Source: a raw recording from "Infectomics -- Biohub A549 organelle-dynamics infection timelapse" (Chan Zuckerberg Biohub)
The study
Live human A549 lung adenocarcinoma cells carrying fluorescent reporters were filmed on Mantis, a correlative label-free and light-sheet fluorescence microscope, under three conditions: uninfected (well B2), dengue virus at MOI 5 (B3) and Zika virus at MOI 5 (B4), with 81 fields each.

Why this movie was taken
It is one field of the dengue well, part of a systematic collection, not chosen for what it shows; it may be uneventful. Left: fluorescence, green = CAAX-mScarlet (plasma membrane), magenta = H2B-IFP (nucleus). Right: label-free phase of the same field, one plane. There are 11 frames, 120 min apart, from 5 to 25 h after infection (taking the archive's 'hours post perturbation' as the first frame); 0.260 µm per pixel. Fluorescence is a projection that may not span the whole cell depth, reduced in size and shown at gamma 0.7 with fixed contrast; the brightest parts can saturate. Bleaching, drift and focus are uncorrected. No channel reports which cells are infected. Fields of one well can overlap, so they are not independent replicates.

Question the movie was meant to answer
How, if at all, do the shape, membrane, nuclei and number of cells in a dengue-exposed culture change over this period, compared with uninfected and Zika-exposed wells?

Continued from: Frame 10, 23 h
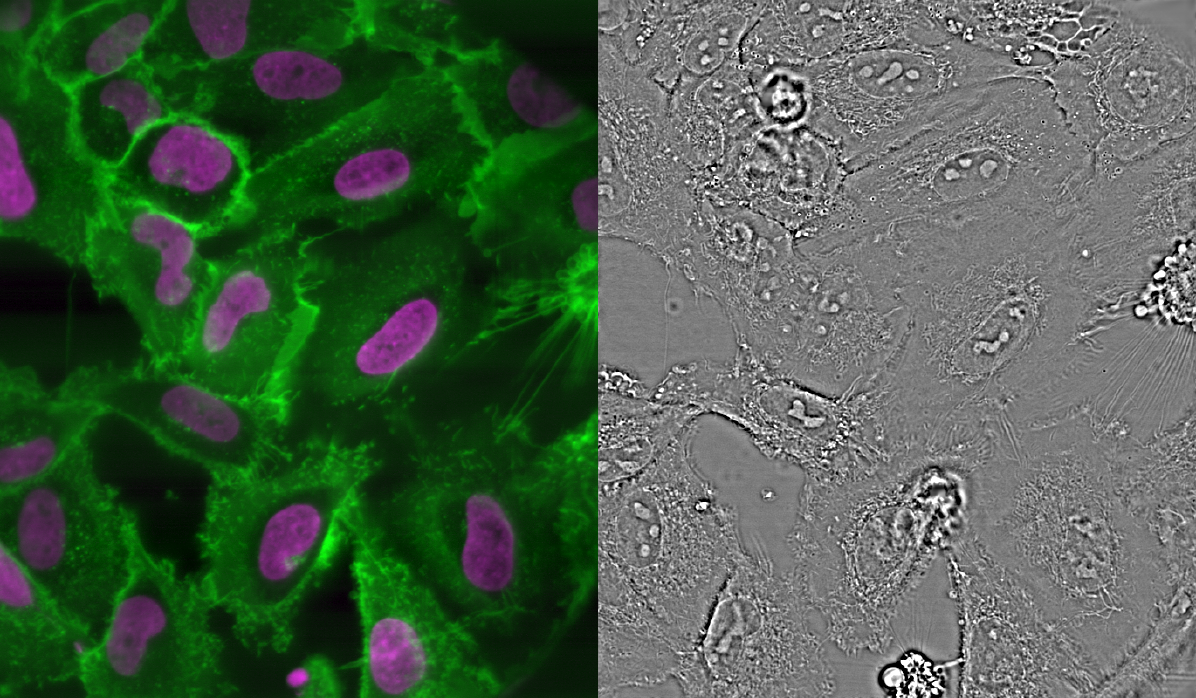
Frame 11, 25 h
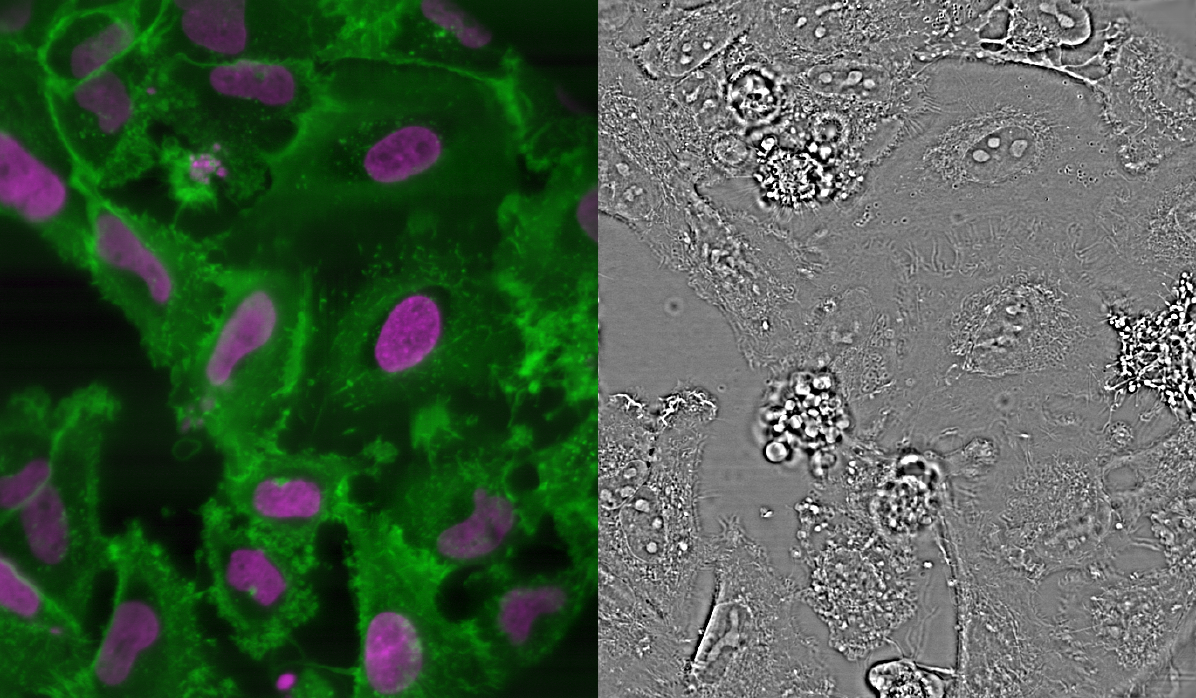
Deaths and probable divisions now occur side by side while the survivors keep adhering and moving. The upper debris-bearing cell has very probably died by apoptosis: its intact nucleus and thick CAAX rim have given way to scattered H2B fragments in a blebbed, granular remnant. The small central cell has very probably died too, since a cluster of blebs with only faint H2B occupies its place and its dim nucleus is gone. The right-edge cell remains ragged and blebbed, which favours death over mitotic rounding.

The lower debris-bearing cell has probably divided. Two smaller nuclei (about 190 and 180 against 250 µm²) lie in its territory, one beside the debris, with notches pointing away from each other; both are too bright to be the lost central nucleus. The lower-right cell has probably divided as well: two dim nuclei, concave sides outward, replace its single one, and their summed H2B nearly equals its previous signal. Mitosis was not caught in either. The daughters beside the upper remnant have partly straightened their bent nuclei, and the free-edge cells persist.

Dengue cytotoxicity is possible but not shown. In other A549 cultures, dengue-induced death became prominent only by 48 h (PMC3817122), so linking these deaths to infection requires an infection marker.

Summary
A549 cells spread by actin-driven protrusion, hold tension through contacts and crawl between partners. CAAX reports their membrane and H2B their chromatin. From 5 to 9 h they ruffled, polarised and tightened the patch. One cell collapsed by 11 h. By 15 h the lobed-nucleus cell had probably died, leaving compact H2B balls. Probable daughters appeared at 17 h, with small nuclei sharing the mother's H2B, and at 21 h as paired, bent nuclei with a new border. Cells repeatedly stretched, retracted and respread while nuclear notches came and went.

Late probable deaths were one at 23 h and, by 25 h, the upper debris-bearing cell, the small central cell and probably the right-edge cell, which had let go at 23 h. The free-edge cells survived. In the same last interval the lower debris-bearing cell and the lower-right cell probably divided, so death and proliferation ran together. Dengue entry and replication were never visible.

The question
This movie answers the question partly. Cell shape and membrane changed continually, but mostly through reversible migration (5, 11, 15 and 21 h). Most nuclei stayed uncondensed, while chromatin fragmentation or shrinkage marked scattered deaths (11, 15, 23 and 25 h). Nuclei in view rose from about 9 at 5 h to about 20 at 25 h. Immigration and division both could contribute, so this is not a growth rate.

No general rounding or detachment developed by 25 h. That agrees with other work in which A549 cells, all infected with dengue-2 at MOI 5, looked like mock cells at 28 h (PMC3966871), and dengue-induced death became prominent only by 48 h (PMC3817122). Three uninfected fields, from one well, also gained nuclei and showed mitoses and notched or budded nuclei; no cluster of blebbed, chromatin-fragmented corpses like this one was evident in them from 15 to 25 h. One Zika field and a second dengue field held some refractile, blebbed bodies. The excess of corpses here is therefore suggestive, but so few non-independent fields, without an infection marker, cannot establish an effect.

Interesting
1. Nuclear notches recur beside CAAX puncta in moving cells and then relax (9–21 h). A centrosome-endosome cluster may press on the nucleus. Viral compartments are less likely this early, since mature dengue viroplasms were seen at 48 h elsewhere (PMC8699624), and an uninfected cell kept a similar notch for hours. I am moderately confident of the reversibility, less of the cause. Image pericentrin, Rab11 and dengue NS3 or dsRNA, in mock wells too.

2. Living cells carried refractile corpses over intact nuclei for hours. One body was carried from 5 h and passed to a neighbour by 15 h; another was carried by the oval-nucleus cell from 13 h. The first body's later carrier probably divided by 25 h and the oval-nucleus cell probably died, so the burden does not dictate fate. Engulfment is uncertain, as is any viral uptake. Test with z-stacks, a pH-sensitive corpse label, LAMP1 and viral antigen.

3. The probable daughters at 21 h had strongly bent nuclei that had partly straightened by 25 h. Slow nuclear reshaping after mitosis could explain this, with or without infection; uninfected daughters were also curved at first but had rounded within about two hours. I am fairly confident of the shape change, less of the division, because their summed H2B exceeded the mother's. Film every 5 min with a cell-cycle reporter, lamin label and infection marker, comparing mock daughters.

